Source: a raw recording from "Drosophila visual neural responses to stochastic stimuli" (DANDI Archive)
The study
The authors image motion-detection neurons in the optic lobe of living fruit flies. Direction-selective T4 (light edges) and T5 (dark edges) cells compare signals from neighbouring points in space. Ion channel expression is altered in single cell types to ask how input timing relates to the speed tuning of motion detection.

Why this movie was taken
By its label (T4T5_GC6f_Mi1) it is a genetic control, a female with the Mi1 driver and no manipulation. T4 and T5 express GCaMP6f (brighter when calcium rises), imaged by two-photon at 930 nm. Left panel: fluorescence, fixed contrast. Right panel: dF/F against each pixel's 25th percentile in this clip, linear from -38.9% (black) to +638.6% (white), dim pixels damped. Raw frames 1-780 of 11199, 4 averaged per frame: 195 frames, 0 to 59.69 s, about 0.31 s apart, assuming the stated 13 Hz (the series header says 3 Hz, taken to be an error). Visual stimuli were used in the session, but what was shown and when is not stored. Scale not recorded; view may be rotated or mirrored. 1 px smoothing, enlarged 2x. Frames appear already motion-corrected, so black margins and jumps can occur; bleaching is not corrected. Horizontal stripes or uniform flicker are probably stray stimulus light. Layers and cell types are not labelled. The clip was not chosen for its content and may be uneventful.

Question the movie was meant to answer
Does calcium in T4 and T5 neurons of this control fly change during the session, and if so where and when?

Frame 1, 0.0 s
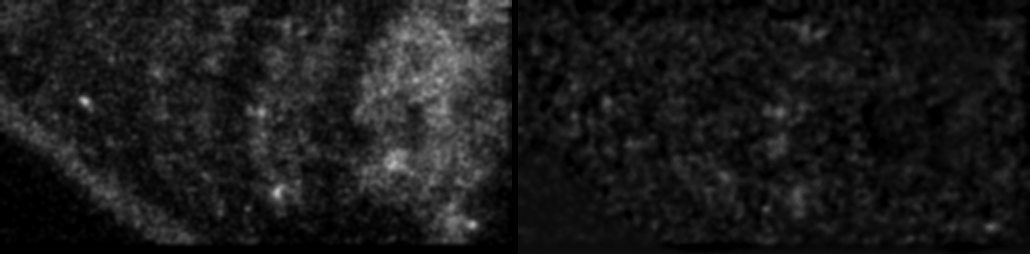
T4 and T5 neurons are the fly's first direction-selective cells for motion. From other work, T4 dendrites in medulla layer 10 compare light-edge signals from neighbouring points in space, while T5 dendrites in the first lobula layer do the same for dark edges. Both send axons to the lobula plate, where four layers each receive terminals tuned to one of four directions (PMC5582866), and both have their cell bodies in the cortex beside the lobula plate (PMC6797552). Mi1 is a major input to T4 (PMC5435463) but not T5. The study alters channels in such input cells to ask whether their timing sets speed tuning; this fly carries the Mi1 driver without manipulation, so it shows the normal state. GCaMP6f brightens when calcium enters T4 or T5 processes, though more slowly than the voltage changes that drive it.

At this moment the neurons are mostly near their resting calcium. GCaMP6f outlines bands of neuropil, probably lobula plate layers. Beside them lies a brighter, broader region packed with rounded outlines, which fits T4/T5 cell bodies better than another layer. An oblique strip along the tissue margin I cannot assign securely. The dF/F is low and grainy almost everywhere, with only faint patches along one middle band; these could be weak calcium in a few terminals or photon noise. Bright resting spots may simply hold more indicator.

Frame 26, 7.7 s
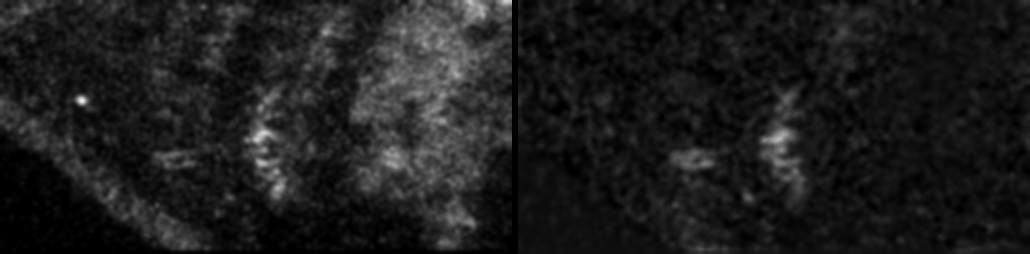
A subset of T4/T5 neurons now takes in calcium, after several weaker, brief events. Terminals in the middle band are mildly active until about 2 s. At 4.0 s a compact group surges beyond the far end of the middle band, on the side facing the broad region, and flickers there until about 7.4 s. Another short stretch of the middle band and a thin process leading to it brighten at 5.2-5.5 s, then nearly go quiet. Between 7.4 and 7.7 s this same stretch rises abruptly, showing fine, comb-like processes, together with a patch of the neighbouring band nearer the tissue margin. The broad region and the rest of the bands hardly change, which argues against stray light or a whole-tissue shift.

Neighbouring columns probably crossed threshold together as a stimulus moved over their part of visual space, opening voltage-gated calcium channels in their processes. The separate flickers before it may be weak drive or spontaneous activity. The two sites active at 7.7 s could be different compartments of the same cells or cells in two layers; these frames cannot tell, nor whether T4 or T5 responded. The faint patches noted at 0.0 s lay along this same band and strengthened within 0.6 s, so they were weak calcium rather than noise.

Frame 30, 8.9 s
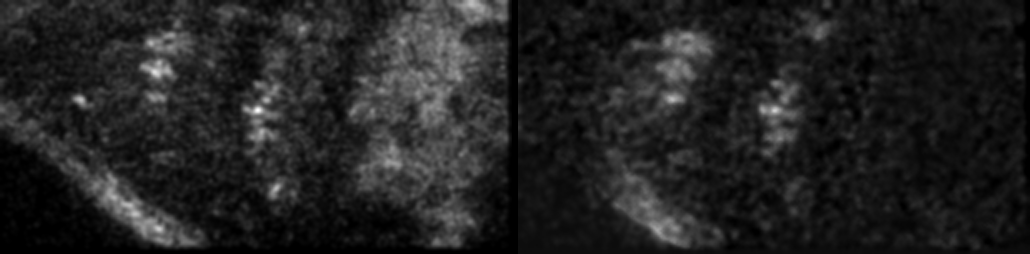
The calcium response is moving to other T4/T5 processes rather than growing in place. The outer patch and the lower end of the middle band stay active until about 8.3 s, then fade. By 8.6 s, calcium is high farther along the middle band and begins rising in a new outer-band site, which is larger and brighter at 8.9 s. A moving edge reaching new columns would probably recruit neighbours this way, since these neuropils map visual space, but the stimulus is unknown.

Between 8.0 and 8.6 s, thin neurites brighten between the old outer patch and the middle band. This favours connected compartments of the same cells, perhaps axons and terminals, over two unrelated sites, though overlapping neurites remain possible.

The margin strip also brightens, mainly from 8.6 s. It could hold responding processes, but small tissue movement could contribute. The broad bright region still shows little dF/F, so the response remains local.

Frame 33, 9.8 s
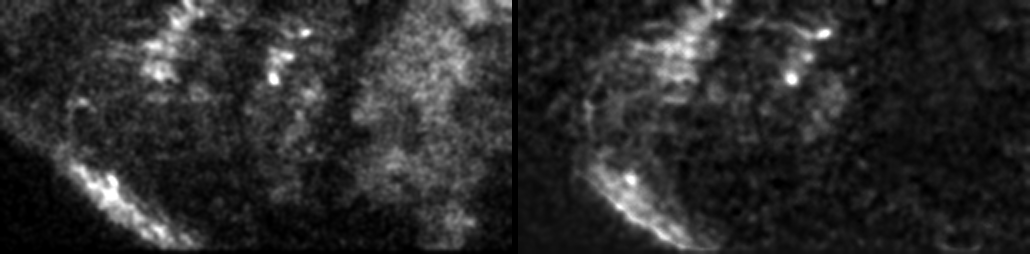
The T4/T5 response keeps travelling along the bands and now recruits more of each pathway. In the middle band, calcium falls at the 8.9 s site by 9.2 s, then rises farther along in the same direction as before. By 9.8 s a few compact spots there, probably individual terminals, are very bright, one having surged within about 0.3 s. The outer band extends the same way, but its earlier portion stays active. The ordered advance fits successive columns seeing a moving stimulus, though that stimulus remains unknown.

The margin strip is recruited in order too: its lower end rises first, from about 8.3 s, and its upper part follows through 9.8 s, in step with the advance in the bands. Thin fibres curving between the strip and the outer band gain calcium as well. Small tissue movement would not produce such a sequence. The strip may be a dendritic layer that maps the same columns and whose axons feed these terminals, but the fibres cannot be traced end to end.

By 9.8 s a weaker, diffuse rise appears beyond the middle band, toward the still quiet broad region, perhaps in another lobula plate layer.

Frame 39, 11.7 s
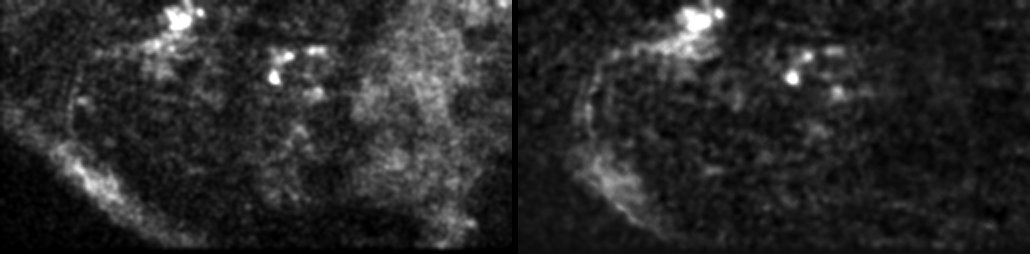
The T4/T5 response peaks and then subsides unevenly. The diffuse rise noted beyond the middle band resolves by 10.2 s into a cluster of bright spots, probably terminals. They stay active for about a second, so a further group of cells was recruited, perhaps in a neighbouring layer. By 11.4 s most of this cluster has faded, starting with the end farthest from the middle band's compact spots, which remain bright.

The margin strip as a whole is brightest at about 10.2-10.8 s, but the wave is still crossing it: the lower end falls back to rest by 11.7 s, while the upper end peaks near 11 s and is still clearly raised. The outer band behaves alike, losing calcium in its earlier portion while its far end stays very bright. Input has probably ended for the columns crossed first, where pumps are clearing calcium, and is only now ending for the last.

A curving fibre now runs almost continuously from the strip to the outer band. This strengthens the idea that axons link dendrites to terminals, without identifying T4 or T5.

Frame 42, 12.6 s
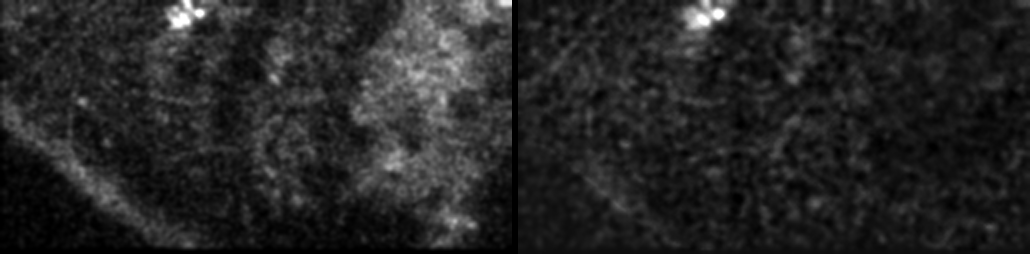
Most of the responding T4/T5 processes now return toward resting calcium, leaving one persistent site. The curving fibre loses its continuous signal between 11.7 and 12.3 s, together with the adjoining outer-band neuropil. The middle band's compact spots, still bright at 12.0 s, are dim by 12.3 s and nearly at baseline by 12.6 s. The margin strip also falls to a weak glow, its upper end last. Such a quick shared decline suggests that input ended and pumps and exchangers are clearing calcium, with the indicator's own decay adding some delay.

The outer band's far end is the exception: its calcium peaks only at 12.0-12.3 s and is just starting to fall. Because nearby terminals cleared within about 0.6 s, slow indicator decay alone is a weaker explanation. These terminals lie at the end of the wave's path, so they were probably driven last. They also lie at the edge of view, so the response may continue in columns outside it.

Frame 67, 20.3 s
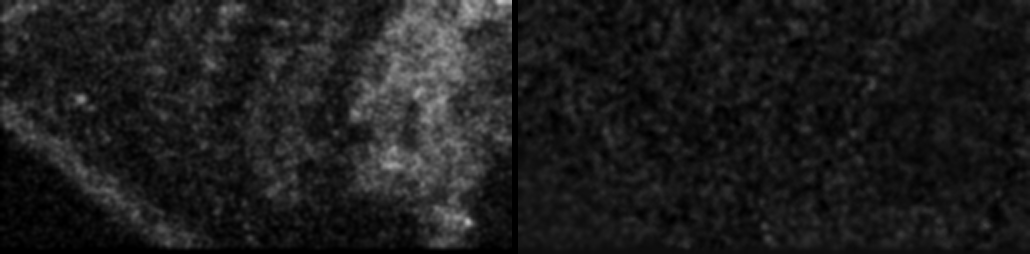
The first T4/T5 wave ends, but a smaller, separate group responds before the neurons come to rest. The last active terminals, at the outer band's far end, lose their strong GCaMP6f signal by 13.8 s, within about 1.2 s. They therefore had no long-lasting calcium load; pumps and exchangers cleared the calcium once drive stopped.

Meanwhile calcium rises anew partway along the middle band, roughly doubling there between 12.6 and 12.9 s, and weakly in the outer band. By 13.2-13.5 s a thin fibre leads toward this site from the far side of the outer band, not from the margin strip, which is falling. This is new input, because the site brightens while its neighbours dim, and its axons probably come from dendrites outside the view. It fades by about 15 s.

From then to 20.3 s, dF/F is featureless noise. The margin strip and the broad region still glow, so this light reflects indicator content and resting calcium rather than activity. The quiet suggests that no effective stimulus reached these cells, but its timing is unknown. Their full recovery shows that the earlier wave was a transient, reversible response.

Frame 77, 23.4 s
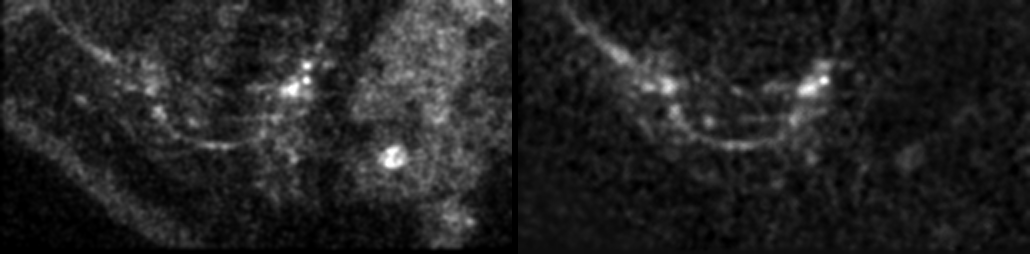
After the rest, T4/T5 neurons respond again and the activity travels along the bands in the same direction as the first wave. Calcium rises at the lower end of the middle band by 21.2 s, and a compact spot there peaks near 22.5 s, then fades. By 23.4 s different spots farther along the band are very bright. Thin fibres join the bands: by 22.8 s one links the active outer-band spots to the middle band, and by 23.4 s further, roughly parallel fibres have been recruited beyond it. This fits axons of neighbouring columns crossing threshold in turn, probably to a moving stimulus.

The outer fibre continues past the outer band out of view, and the margin strip stays quiet. The axons active now therefore probably come from a second dendritic region outside the view. T4 and T5 keep their dendrites in different neuropils, so the two responses may involve different cell types, but these frames cannot say which.

One round, compact site in the broad region also brightens, its dF/F rising to about 70% between 22.2 and 23.4 s. Its size and outline fit a single T4 or T5 cell body, so calcium or its drive can reach the soma, though far more weakly than the terminals.

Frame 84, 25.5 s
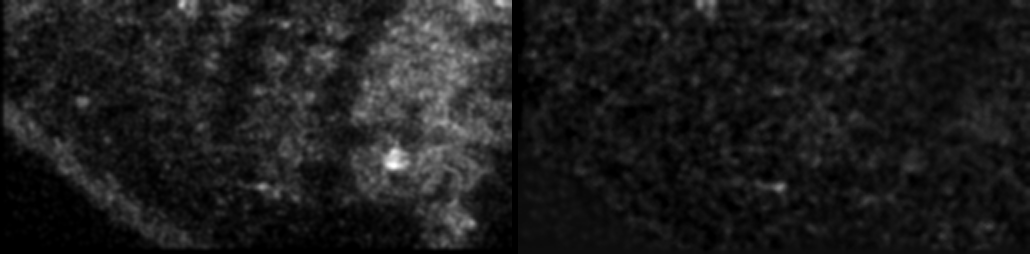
The second T4/T5 response makes one last advance and then collapses. Until 24.0 s, calcium spreads to further compact spots along the middle band, in the same direction as before, while the outer band and its long fibre fade. The linking fibre shrinks to a short segment. By 24.6 s only the far end of the middle band keeps a clear, weakened signal, and by 24.9 s it is near baseline. The sites recruited last are thus the last to clear, as expected if each column is driven briefly and then extrudes its calcium.

This response lasted about 3.5 s, against roughly 6 s for the first, and never visibly engaged the margin strip, so it was probably not an exact repeat.

Two small sites outlast the wave. A tiny spot at the lower end of the middle band appears by 24.3-24.6 s, and a patch at the outer band's far end, at the edge of view, is active by 24.9 s. Both remain raised at 25.5 s, perhaps a few terminals under separate drive.

The cell-body-like site in the broad region also stays raised, with dF/F still near 50% at 25.5 s, and a second, fainter area there has risen by 24.0 s. Calcium clears much more slowly in these bodies than in the terminals, as expected where a larger volume has relatively less membrane for extrusion.

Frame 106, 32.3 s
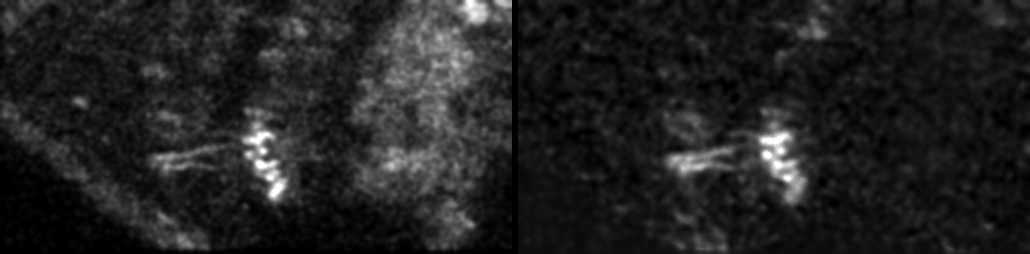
After about two seconds with most processes at rest, T4/T5 neurons respond a third time, but calcium now builds largely in place instead of travelling along the bands. The lone spot seen at 25.5 s is gone by 26.5 s, while the patch at the outer band's far end lingers until about 29.5 s. At 28.9 s a short stretch of the outer band, well away from that patch, is active, with faint processes in the middle band. Both regions strengthen by 30.2 s and hold or dip slightly until 31.4 s. Then calcium in the middle band jumps about threefold within 0.3 s, and by 32.3 s a row of spots there, probably terminals, is very bright, joined towards the outer band by two parallel fibres.

Several neighbouring columns are thus active together. Probably weak drive gave way to a stronger one, perhaps a stimulus at a more effective speed or direction, though summation within the cells could also contribute. By 32.3 s a patch at the middle band's far end and the margin strip's lower end rise weakly.

The cell-body-like site in the broad region declines smoothly, from near 50% dF/F at 25.5 s to about 20% by 30 s. Such a gradual fall is slow calcium clearance in a soma rather than a focal shift.

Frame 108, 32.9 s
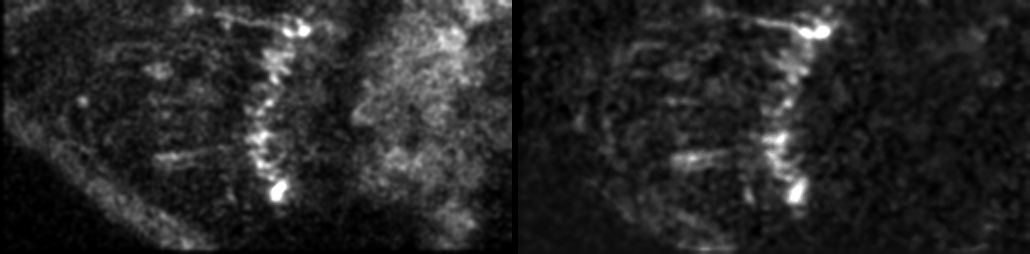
The third T4/T5 response now recruits nearly the whole visible length of the middle band, without the ordered advance of the earlier waves. The far end, only weakly active at 32.3 s, surges by 32.6 s together with a fibre reaching it from the outer side, probably an axon and its terminal. By 32.9 s the stretch between this site and the original row fills with moderate calcium, so recruitment comes from separated foci rather than one moving front. That fits a stimulus driving many columns almost together, such as a wide pattern or several edges, though its identity is unknown, and it makes summation within a few cells a less sufficient explanation.

The original row meanwhile dims in parts, while its lower end strengthens; the two parallel fibres fade. Local drive is therefore uneven within the band.

Weak parallel processes appear in the outer band. The margin strip's faint rise is less secure, because slight tissue movement could produce it.

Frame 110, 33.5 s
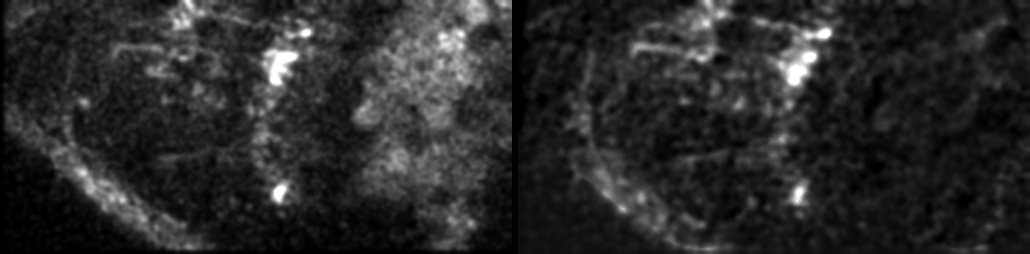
The T4/T5 response is now advancing from the far end of the middle band back toward its lower end, against the direction of the first two waves. The far-end site peaked first, at about 32.9 s, and calcium then surges over two successive frames in a cluster just short of it. Processes in the inner half of the outer band become active in step. Within the original row the focus also slides the same way: most of the row is only weakly active by 33.5 s, while the spot at its lower end stays bright. An edge moving in the opposite direction to the earlier one would recruit columns in this order. Two stretches are crossed at once, however, so a single edge seen by one continuous row of columns would not explain everything; several edges or uneven drive could.

The outer band loses its lower fibre but gains processes in its far portion. At the same time the margin strip brightens steadily, with a thin fibre curving up from its upper end. A sideways tissue shift at 33.5 s sharpens it, but the rise began earlier, at the lower end, so it is probably real calcium. The strip's lower end rose with the original row and its upper part rises with the far portion of the outer band, which suggests that strip and bands share one map of columns.

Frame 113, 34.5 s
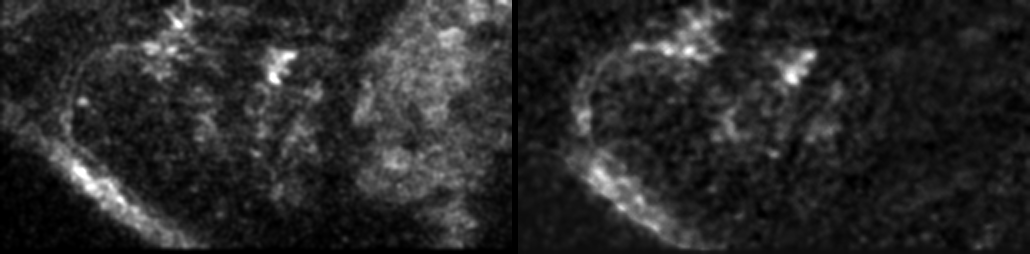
The T4/T5 response now engages the pathway joining the margin strip and the outer band, while the reversed advance continues in weaker form. In the middle band, the bright spot at the lower end is nearly gone by 34.2 s and the far-end site has faded by 33.8 s. The cluster just inside the far end persists but dims by 34.5 s, so drive is ending there or calcium removal is overtaking it. In the inner half of the outer band, active patches move toward the lower end from 33.5 to 34.5 s, and similar patches do so beyond the middle band, facing the broad region. These are probably terminals in two further layers, driven in the same reversed order.

Meanwhile the strip brightens further. Fine fibres curving from its upper end carry calcium by 33.8 s, and by 34.2 s they run almost continuously into the outer half of the outer band's far portion, which becomes strongly active. This repeats the first wave's layout: the strip probably contains dendrites whose axons feed these outer-band terminals. The second response likely used other cells. A slight tissue shift around 33.5 s may exaggerate the earliest changes.

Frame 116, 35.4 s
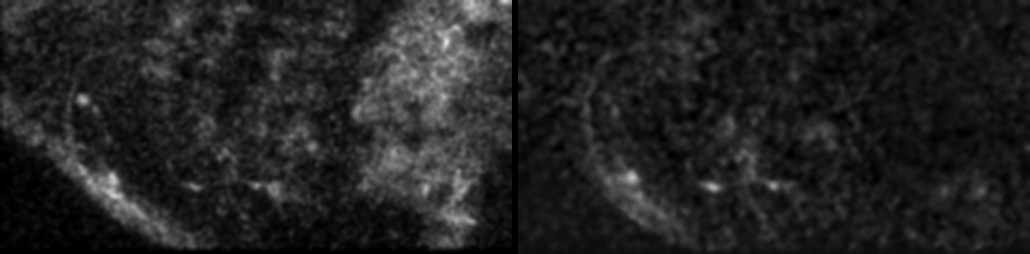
Most T4/T5 processes that took part in the third response are now returning to rest. The middle band's remaining cluster and the outer band's far portion lose much of their calcium by 34.8 s and are close to baseline by 35.4 s. The curving fibres fade with them, while the margin strip declines more slowly and keeps a weak glow with one brighter focus. This order suggests that drive ended across the connected pathway, with calcium lingering longer in the strip, perhaps because its load is larger or its clearance slower.

The reversed advance meanwhile reaches the lower ends of the bands. Two compact sites there appear by 34.8 s, stand out at 35.1 s and dim slightly by 35.4 s, when fine processes show between and around them. They lie where the patches that moved along the inner part of the outer band and beyond the middle band were heading, so they are probably the last columns of the same wave rather than a separate input. A slight focal shift may contribute, since the broad region also shows faint new patches.

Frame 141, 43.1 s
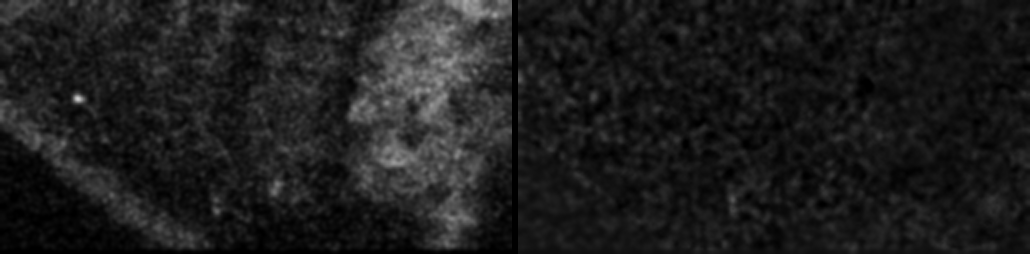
The T4/T5 neurons return to rest and remain there for several seconds. The margin strip and its curving fibre lose their raised calcium by 36.6 s, so the lingering signal noted at 35.4 s reflected slightly slower clearance rather than lasting drive. The small group at the lower ends of the bands also shuts off, apart from one faint spot that is gone by 37.8 s. Probably no effective stimulus reached these columns, and pumps and exchangers restored resting calcium as after the first wave.

At 43.1 s a short, faint process appears low in the outer band, with a small spot at the middle band's lower end. This may be weak new input to a few terminals, but it barely exceeds noise.

The cell-body-like site in the broad region stays a little brighter than its surroundings while its dF/F is flat. This is its resting light, so the larger signal it gave after 23 s was a true, slow calcium rise.

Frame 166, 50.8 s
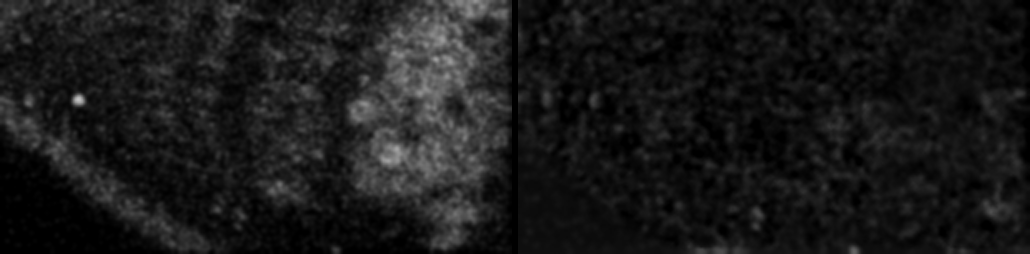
T4/T5 neurons respond a fourth time, and the activity travels along the bands against the direction of the first two waves, as in the later part of the third. After quiet at 44.3 s, calcium rises first at the far end of the outer band's inner half at 45.5 s, and in the middle band by 45.8 s. Both advance together and are strongest at about 46.8 s, with a fibre approaching from outside the view on the margin side. By 47.7 s activity has moved farther down, and terminals at the middle band's lower end stay active until about 49.5 s, reached by another, nearly continuous fibre, probably an axon. dF/F is near baseline by 50.8 s.

Neighbouring columns were probably crossed in reverse order, as if an edge moved the other way. The outer half of the outer band, strongly driven by the first wave, now responds only weakly, while the inner half takes over. From other work, neighbouring layers 1 and 2 of the lobula plate prefer opposite horizontal directions (PMC5582866), so these halves may be those two layers, although no marker confirms this.

The margin strip stays quiet and the active fibre follows the route seen in the second response, so these cells probably have their dendrites elsewhere. The faint activity at 43.1 s did not persist, so it was probably noise or a very brief event.

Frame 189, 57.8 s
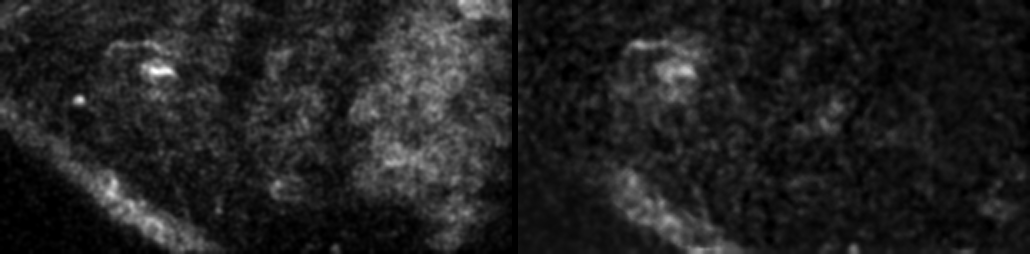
T4/T5 neurons rest for several seconds, then respond a fifth time, and calcium again moves along the bands in the direction of the first two waves, opposite to the fourth. dF/F stays at noise level until 54.2 s. At 55.4 s faint processes appear at matching positions in the outer and middle bands. By 56.6 s a row of middle-band spots, probably terminals of neighbouring columns, is very bright, with roughly parallel processes active in the outer band.

By 57.8 s these sites are almost at baseline, so their drive was brief and calcium was cleared within about 1.2 s. Calcium is now high at the outer band's far portion, which an arched fibre approaches, and along the margin strip. The strip follows the same order as the bands: its lower end rises from about 56.6 s, while the early columns are still active, and its upper part is only beginning to rise. It also joined the first and third responses. This strengthens a functional link, probably dendrites and their terminals mapped in parallel, although no continuous fibre joins them here. The dendrites of the earliest cells may lie just beyond the strip's visible lower end.

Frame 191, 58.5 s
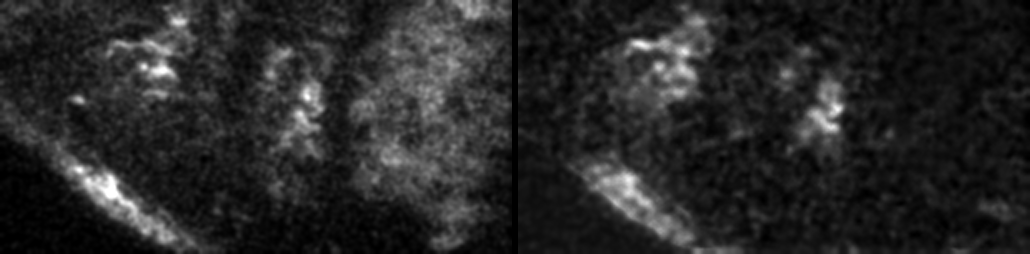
The fifth T4/T5 response enters a second, stronger phase that engages three sites almost together. By 58.2 s calcium surges in the arched fibre and the outer band's far portion, and by 58.5 s it reaches a further spot there, continuing the advance. The margin strip rises over the same frames and extends toward its upper end. A slight tissue shift may sharpen its edge at 58.2 s, but the continued gain looks like real calcium.

Terminals on the middle band's side facing the broad region, faint at 57.8 s, also become very bright, while a small spot on the band's opposite side peaks at 58.2 s and dims. These sites at different depths may be separate layers with different preferred directions. The deeper cluster resembles the one that joined late in the first response, alongside the strip. Possibly the strip's dendrites feed it as well as the outer band, though shared stimulus timing explains this equally well. The broad region stays quiet, so the calcium stays confined to neurites and hardly reaches the probable cell bodies.

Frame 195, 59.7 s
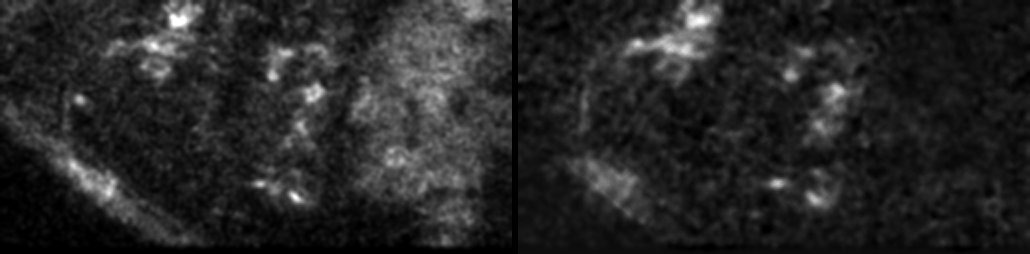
The fifth T4/T5 response is handing over between compartments as the clip ends. The margin strip's lower part loses calcium quickly after 58.5 s, while its upper part stays high until 59.4 s and only then falls. Meanwhile a curving fibre brightens and by 59.4 s runs almost unbroken from near the strip's upper end to the outer band, supplying the link I found missing at 57.8 s. This supports dendrites feeding outer-band terminals, though a small gap remains. Voltage spreads along axons in milliseconds, so the fibre's delay behind the lower strip probably means that it serves the upper, later-driven columns. The outer band's farthest spot is brightest at 59.7 s, continuing the advance.

The deeper middle-band cluster peaks at 58.8 s and dims. From 59.1 s separate terminals near that band's lower end rise, reached by a thin fibre. They lie at the end where this wave began, so a second edge may be entering there, but the clip stops before this can be tested.

Calcium in this control fly therefore changes repeatedly, in five brief, local responses separated by rest.

